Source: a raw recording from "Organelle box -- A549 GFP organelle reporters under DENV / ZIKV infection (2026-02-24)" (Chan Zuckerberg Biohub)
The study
Live A549 human lung adenocarcinoma cells, each well carrying one GFP-tagged organelle marker, were imaged in 3D every 6 h on a spinning-disk confocal in two uninfected wells, one with Dengue virus and one with Zika virus. The collection pairs organelle reporters with label-free phase across these conditions.

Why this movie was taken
It is one uninfected control field, well A5, of 17 control fields with this marker (wells A5, B5); nobody chose it for what it shows. Left: GFP-tagged RAB11A, a marker for recycling endosomes, as the archive's maximum projection, which may not span the cells' whole depth. Right: the same field in label-free phase, one plane, reconstructed from brightfield. There are 4 frames, at 0, 6, 12 and 18 h after the first frame; 0.352 µm per pixel. Fluorescence is reduced in size and shown at gamma 0.7 with contrast fixed across this marker's movies; the brightest parts can saturate. Bleaching, drift and focus were given no added correction. Cells can move, divide or detach unseen between frames. Virtual-stain channels are not shown, and no channel reports infection.

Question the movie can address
In cells given no virus, how do the RAB11A signal, cell shape and cell coverage compare across 18 h, as a reference for the infected wells?

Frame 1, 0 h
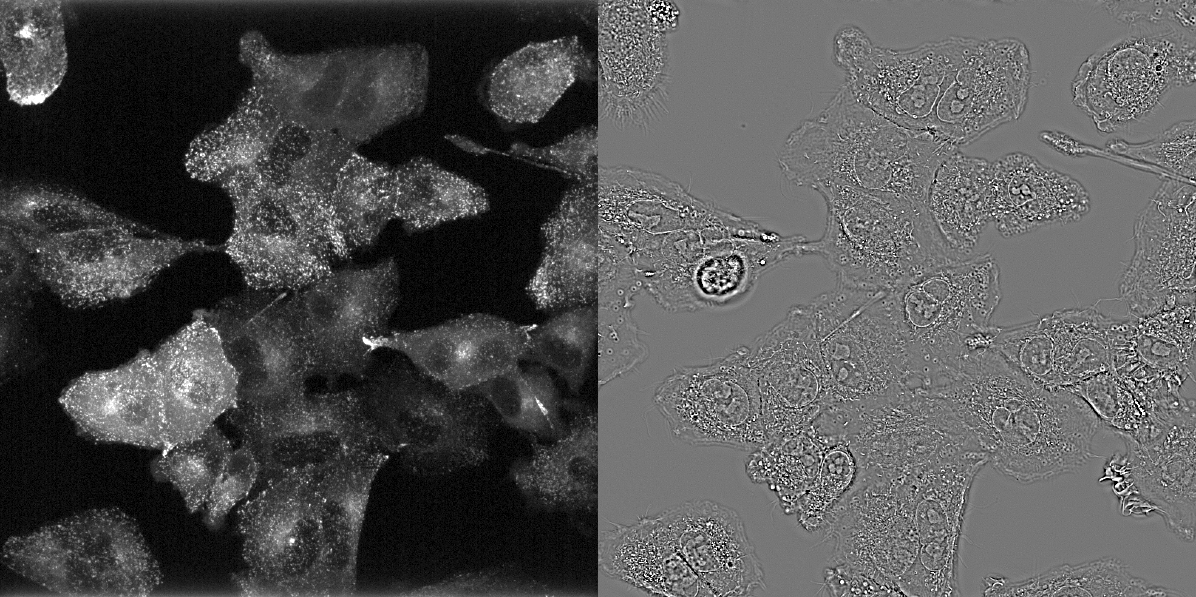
These A549 lung epithelial cells continually take up plasma membrane and its receptors and send much of it back through recycling endosomes. RAB11A is a small GTPase that, when GTP-bound, recruits motor adaptors and tethers to these carriers. In other cells they gather around the centrosome and travel along microtubules to the surface, also supplying protrusions and the bridge between dividing daughters. Flaviviruses remodel host membranes heavily, so these virus-free cells show how much RAB11A distribution, cell shape and coverage vary without infection.

At the start about 32 cells form spread, flat islands with open substrate between them, about 30% of the field, so they have room to migrate and divide. RAB11A marks many small puncta throughout the cytoplasm, a brighter juxtanuclear patch in several cells, probably the pericentrosomal recycling compartment, and concentrations at some edges and process tips. Nuclei are mostly darker. Neighbours differ greatly in brightness, and the brightest pair also has a diffuse haze, suggesting unequal reporter expression with a cytosolic or out-of-focus pool. Phase shows intact nuclei with nucleoli and granular cytoplasm. One compact, refractile round cell overlaps the lower of two elongated cells and adds no distinct RAB11A signal to that cell's own puncta; it could be mitotic, dying or loosely attached, and one frame cannot decide.

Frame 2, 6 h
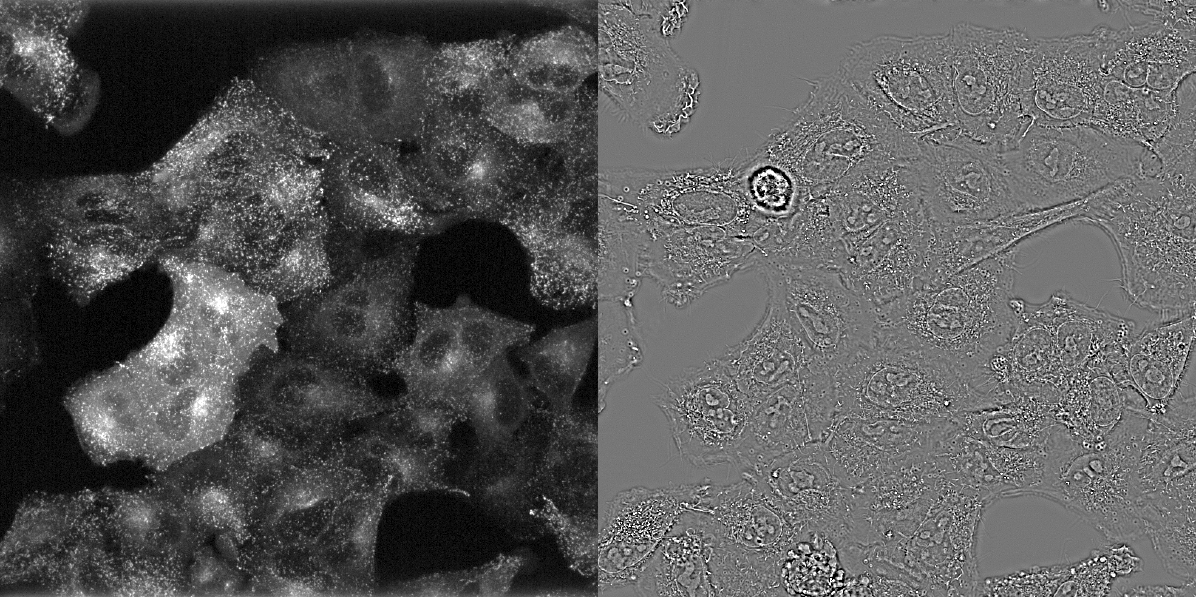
The islands have joined into a nearly continuous sheet, leaving smaller, smoothly curved gaps, so the uninfected population is gaining ground: bare substrate has halved, from about 30% to 15% of the field. Nuclei have risen from about 32 to 41, so covered area per cell has not grown. Added cells, from division or entry from outside the field, therefore account for most of the gain, while migration places them in the open substrate. Division probably contributes, though no mitosis was caught: the brightest pair is now a group of four cells of similar brightness, each with its own nucleus and juxtanuclear patch. The concave gap edges suggest contractile tension along free borders.

RAB11A remains punctate. More juxtanuclear patches are present, roughly in step with the added cells, so a shift of recycling endosomes toward the cell centre is not shown. The brightest process tip of the first frame is gone, but RAB11A still concentrates along one free edge and at a process tip beside the lower gap, so carriers still gather where borders are free.

A refractile round cell without bright RAB11A signal lies about 34 µm from the earlier one's position; if it is the same one, ordinary mitosis becomes less likely and death or loose attachment more so. A second compact cell, heavily blebbed, has appeared at the lower field edge; blebbing fits apoptosis, though cells can also bleb while dividing.

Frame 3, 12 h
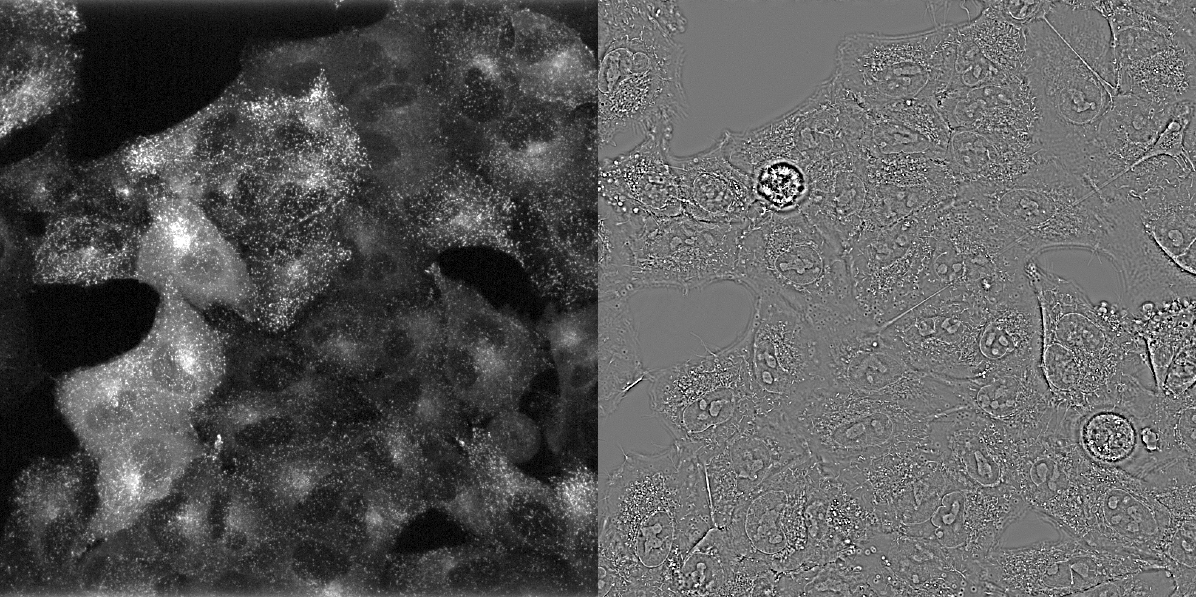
The uninfected sheet keeps closing over free substrate, from about 15% bare to 9%, while nuclei rise from about 41 to 47; division or entry is still supplying cells. The gap along its lower side is reduced to a small opening. The broad left-hand bay has been cut in two where cells at the field margin meet the bright group, leaving two smooth-edged gaps that together cover about a third less than before. Cells also rearrange within the sheet: the brightest group still shows four nuclei and juxtanuclear RAB11A patches, so no net division there, but its top cell has shifted toward the neighbouring island and now meets the others through a narrow neck. Each cell carries its own patch and dispersed puncta as it moves, so the recycling compartment probably follows the centrosome and nucleus.

A smooth round cell, about 19 µm across, has appeared within the lower-right part of the sheet. Its RAB11A is dim and diffuse with no juxtanuclear patch; it may be in mitosis, but early death is possible. The blebbed cell at the lower edge is gone and flat cells occupy its place. The older round cell beside the upper island has moved only about 4 µm, so mitosis is now unlikely if it is the same cell. It does overlie a faint diffuse RAB11A haze, also present at 6 h, perhaps out-of-focus reporter.

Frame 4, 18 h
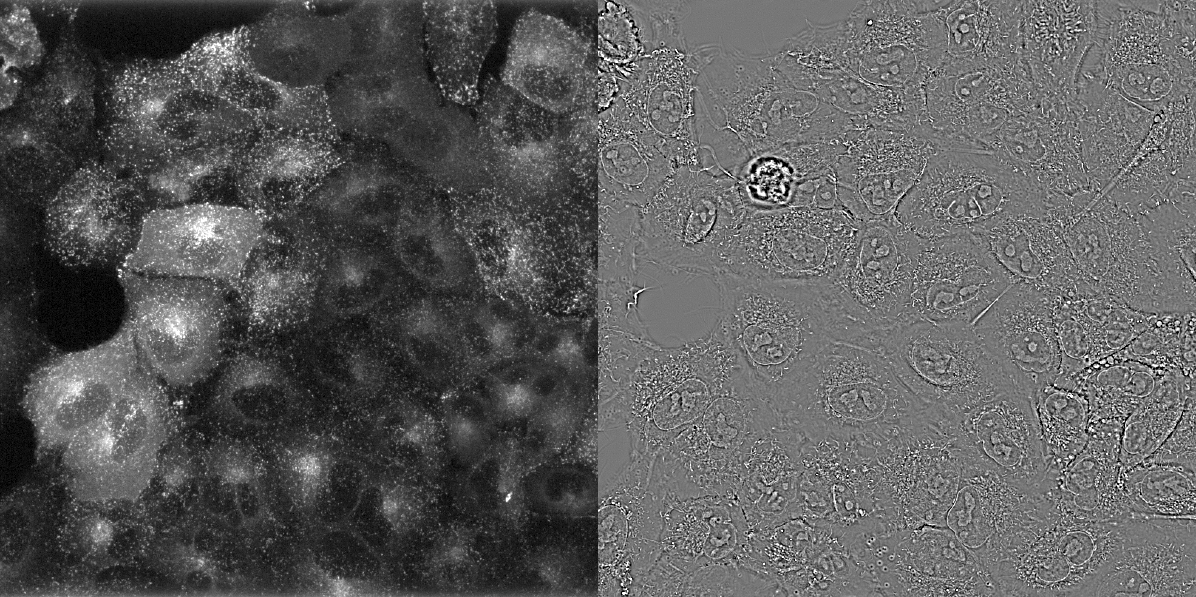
The uninfected cells have nearly completed a confluent sheet, with bare substrate down from about 9% to 3%: the upper gap has shrunk to a remnant, the small right and lower openings have filled, and the left-hand gap is smaller and rounder, with another remnant at the field margin. Nuclei now number about 50 against 32 at the start, so the cells have filled the space mainly by becoming more numerous. A rise of about 1.6-fold in 18 h is close to what division alone would give at a doubling per day, as reported for A549 cultures (PMC8269359), although entry from outside the field is not excluded and no division was caught. Migration distributes the cells into the gaps.

The bright group still shows four juxtanuclear RAB11A patches, so again no net division there. Its narrow neck is gone: the top cell is now broad and polygonal, meeting its neighbour along a straight border. RAB11A puncta line parts of its edge, perhaps carriers delivering membrane or adhesion proteins. Elsewhere the compact patches and dispersed puncta persist, with no widespread redistribution.

The lower-right round cell has been replaced by small, closely packed adherent cells, which fits mitosis and respreading, but detachment or death is possible. The older round cell keeps its place but now looks lobed and irregular, favouring death. Infected wells should therefore be judged against this background of crowding, cell-to-cell variation and occasional rounding.

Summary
A549 cells recycle internalised membrane and receptors through RAB11A carriers, which in other cells move along microtubules between a pericentrosomal compartment and the surface. At 0 h, these uninfected cells formed separate islands, with RAB11A in dispersed puncta, juxtanuclear patches and a few bright edges and process tips. By 6 h, the islands had joined around smooth, concave gaps. The gaps shrank unevenly through 12 h, and at 18 h the sheet was nearly confluent. Nuclei rose from about 32 to 41, 47 and 50, while covered area per cell fell by about a tenth, so added cells, not flatter ones, mainly filled the space. Division at the ordinary A549 rate of about one doubling per day (PMC8269359) could supply them; entry from outside the field may contribute.

The brightest pair at 0 h was a group of four by 6 h, then kept four patches while its top cell narrowed its link to the others at 12 h and became broad by 18 h. One refractile round body, probably a dying cell, was present in every frame. A blebbed cell was seen only at 6 h, and a smooth round cell, possibly mitotic, only at 12 h.

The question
The movie answers this partly. Coverage is clearest: bare substrate fell from about 30% of the field to 15%, 9% and 3%, and three other control fields went from 23–40% to 1–5%. Cell shape shifts from free-edged and sometimes elongated at 0 h to mostly flat and polygonal, with occasional rounding. RAB11A stays punctate with juxtanuclear patches in all four frames; patches increase roughly with cell number, and neighbours differ widely in brightness throughout. Median RAB11A brightness over covered areas fell by about a tenth, with falls of 7–11% in the three other controls, which bleaching or a changing mix of cells could cause; very few pixels saturate, but the projection may miss part of the cell depth. Infected wells need comparison at matched times and densities across all 17 controls.

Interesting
1. RAB11A's brightest process tip at 0 h is gone by 6 h, yet bright free edges and tips remain beside a gap then, and the edge-to-interior RAB11A ratio stays near 0.55 throughout. Edge concentrations may therefore follow individual free borders, with no general shift of recycling toward the cell centre. Confidence is low to moderate, since cell height and focus also change. Test with low and high seeding, a centrosome marker and full z-stacks, measuring the juxtanuclear fraction per cell.

2. The bright pair at 0 h and the similarly bright group of four from 6 h suggest that reporter level is inherited by daughters, making clonal patches. If so, neighbouring cells are not independent samples when testing for viral effects. Confidence is moderate, because no division was seen. Test by imaging every 10 minutes with a nuclear marker and tracking lineages.

3. The left-hand gap keeps smooth, largely concave borders from 6 to 18 h, even as cells divide it in two by 12 h and its total area falls by about two thirds. In other epithelia, crawling edges look rough while contractile actin cables make gaps round and smooth (PMC4510701), so a cable across cells may act here. Confidence is low, since no actin was imaged. Test with an F-actin or myosin marker, laser cuts at the border and myosin inhibition.

